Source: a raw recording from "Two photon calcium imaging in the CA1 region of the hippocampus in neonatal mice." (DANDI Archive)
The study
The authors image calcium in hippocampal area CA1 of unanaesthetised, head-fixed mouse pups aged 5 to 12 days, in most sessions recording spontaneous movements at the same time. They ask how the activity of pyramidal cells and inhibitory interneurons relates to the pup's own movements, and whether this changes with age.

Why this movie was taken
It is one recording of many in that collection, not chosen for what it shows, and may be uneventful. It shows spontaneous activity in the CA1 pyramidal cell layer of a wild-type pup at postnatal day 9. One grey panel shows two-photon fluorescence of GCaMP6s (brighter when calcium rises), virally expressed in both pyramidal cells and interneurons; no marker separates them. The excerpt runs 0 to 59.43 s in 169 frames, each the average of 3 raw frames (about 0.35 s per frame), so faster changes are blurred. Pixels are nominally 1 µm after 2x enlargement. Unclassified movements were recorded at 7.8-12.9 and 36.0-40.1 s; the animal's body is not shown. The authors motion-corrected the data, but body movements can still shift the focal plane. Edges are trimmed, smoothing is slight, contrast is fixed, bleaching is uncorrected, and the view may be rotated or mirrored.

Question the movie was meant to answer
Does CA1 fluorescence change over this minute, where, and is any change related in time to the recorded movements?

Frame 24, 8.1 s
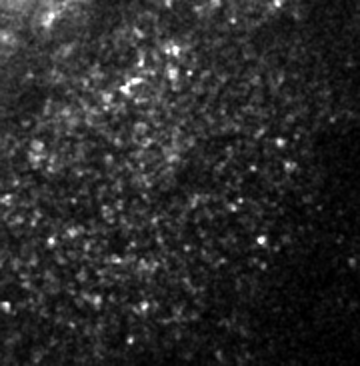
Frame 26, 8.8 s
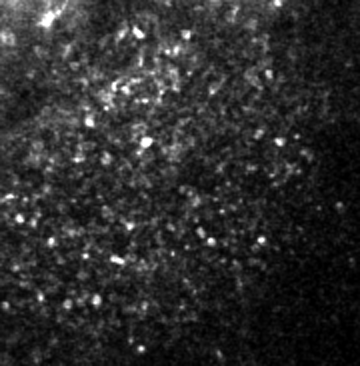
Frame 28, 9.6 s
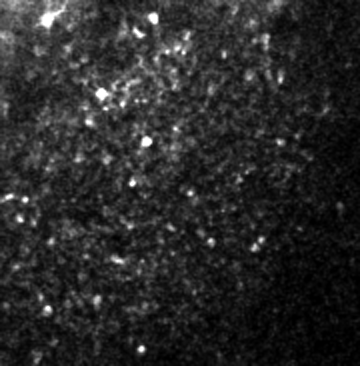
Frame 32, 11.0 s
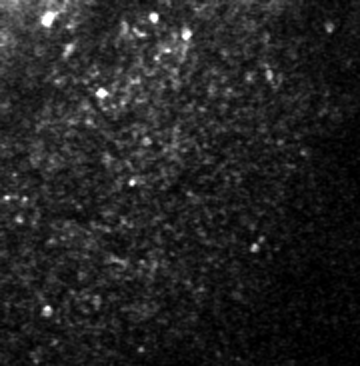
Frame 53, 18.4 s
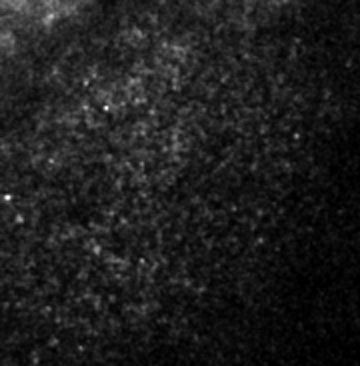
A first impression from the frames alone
Two movements 28 s apart re-engage a shared set of cells that movement-free bouts do not repeat as a set. Seen in frames: the same well-separated somata are bright at 8.8-9.9 s and 37.1-38.2 s. From the earlier measurement, 36 of 69 sites were shared against about 13 expected, and no other pair of bouts showed this. Inference: a feedback-driven assembly, for example through entorhinal cortex. Competing view: similar oblique elongated structures emerge near the top of the layer at 9.9 s and 38.2-38.9 s, so both movements may bring the same depth into focus. Sites that also fired at other times repeat just as strongly, which favours real activity.

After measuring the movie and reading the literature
Two movements light up overlapping hippocampal cells
In one 9-day-old mouse pup, two movements 28 seconds apart were each accompanied, from about one second after they began, by brightening at an overlapping set of hippocampal sites; at least 11 look like ordinary cells active both times, but the focus probably also shifted similarly each time, so the full size of the shared set is unknown.

At postnatal day 9 the mouse hippocampus is leaving a stage in which the pup's own movements drive its activity. The first reader saw two movements, 28 s apart, light the same cells. The overlap is there: 65 of 569 sites peak in both, where about 34 are expected after keeping each site's and each bout's totals (z = 7.1); none of the other 35 bout pairs comes near.

The decisive test, a calcium-independent channel or depth stack, cannot be run on this movie. The nearest substitute, dropping displaced frames, goes against the reader: it leaves roughly the first second of each movement, where sharing is near chance (7 against 7.8). The excess lies later (34 against 7.7), wherever the line is drawn between 0.7 and 2 s after onset, though early sharing also rises to 17 against 8.3 once the line passes 1.5 s.

That late phase is also when the image changes. In pixels without detected transients, the resting texture is least preserved late in both movements (0.81-0.83, against 0.90-0.96 in other bouts), and the leftover patterns resemble each other (r 0.39-0.68; -0.07 to 0.49 with other windows). Late in movement 2, 11.3% of resting bright points fall below 85% of rest, which calcium rises cannot explain; late in movement 1 only 2.3% do. Slow rises and correlated amplitudes also fit a shared shift of focus.

Focus alone does not explain everything. Eleven of 501 sites, chosen only from frames outside movement, keep the same footprint in both movements, against 0.5-1.0 expected; eight of the eleven have events outside movement at least half as large. At a matched level of texture change, shared sites are bright on the way in and dim on the way out (0.54 then 0.11; 0.78 then 0.33), from few frames. I infer a small real core, inflated by focus.

Specificity to movement is not shown. There is one pair of movements in one pup. None of four other testable pups shows such overlap, though their movements differ in kind. A P11 pup shows equally strong recurrence between bouts without recorded movement, with its own dips in texture. Feedback or entorhinal origin is untested.

Averaging three frames blurs timing but cannot copy a pattern across 28 s; in-plane motion correction cannot remove an axial shift. The passages read of the source paper count active cells around movements, not whether the same ones return. Recurring cell sets in neonatal CA1 are described in PMC9762703; only the link to one pair of movements is left as new. The result is a real but confounded overlap in one animal.

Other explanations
1. Both movements bring the same depth into focus (about 0.35 as the main cause). For: in pixels without detected transients, noise-corrected match to resting texture is 0.81-0.83 late in both movements, against 0.90-0.96 in other bouts, although total activity peaks earlier (8-9 s, 0.88). Leftover patterns correlate 0.39-0.68 across late windows of the two movements, -0.07 to 0.49 with other windows: higher, with some overlap. Of 399 resting peaks, 11.3% fall below 0.85 of rest late in movement 2, at most 3.0% in other bouts; 7 dim in both movements, 1.0 expected. Late-late amplitudes correlate between movements (rho 0.59), which fits focus or the same cells. Late-late transients rise slowly (0.75-0.86 vs 0.53-0.55 s) and sites late in only one movement have few events elsewhere (30% of 20, 44% of 25), as cells from a displaced plane would. Oblique elongated structures appear near the top late in both. Against: the strict core and brightness at matched texture change; only 2.3% dim late in movement 1; joint dimming also occurs with a movement-free bout (8 vs 1.4); weak calcium may add to the texture change.
2. A spontaneously recurring assembly with movement incidental (about 0.3). For: 716 (P11) recurs between bouts without recorded movement, with similar peak order in 3 of 3 bout pairs (rho 0.57-0.65). Against: its texture match also falls in those bouts (0.84-0.87) and movements may be unlogged.
3. Generally active cells inflate the overlap: rejected.
4. Lateral shift or pixel noise: rejected as main cause, though noise rises during movement.
5. Processing: the 3-frame average (0.35 s) and slight smoothing blur order and onset but cannot copy a pattern across 28 s. Contrast is fixed; saturated pixels are under 0.3%, capping some amplitudes. The authors' in-plane correction cannot remove axial shift. The excerpt limits the test to one pair.

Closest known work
Nearest: PMC9762703 (opened, passages). Recurring cellular activation patterns ('motifs') in neonatal CA1 two-photon imaging; 5.9 motifs at P3-4, 2.5 at P10-12, when bursts recruit cells almost randomly. Same: recurring active sets. Different: mostly under nitrous oxide, not P9, and not tied to movement in the passages read. Left as new: only that, in one pup, one pair of movements shares a delayed set.
PMC9363116 (opened, passages): movement followed by CA1 activity up to about P9; counts, not identities.
PMC7318612 (opened, passages): axial shifts of several microns with locomotion create false signals, somata less than boutons; basis of rival 1.
PMC7438055 (opened, passages): assemblies in barrel cortex; not movement-linked CA1.
PMC10217913 (abstract only): somatosensory stimulation evokes early sharp waves in about 33% of trials; no cell sets.
PMC6408330 (abstract only): postnatal emergence of replay.

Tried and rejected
Global and block lateral registration: no shift. Resting dots alone: median near 1.0, too coarse to exclude a small shift. Slope on resting texture: unstable at rest (SD 0.20), not used. High-pass negative maps: contaminated by surrounds of bright cells, replaced by raw dimming. Half-decay does not discriminate (0.82-0.85 vs 0.78 s). Repeated order within the late set: not established. Strict footprints were not matched for every site: 11 of 21 late-shared certified sites passed in both movements, 10 did not.

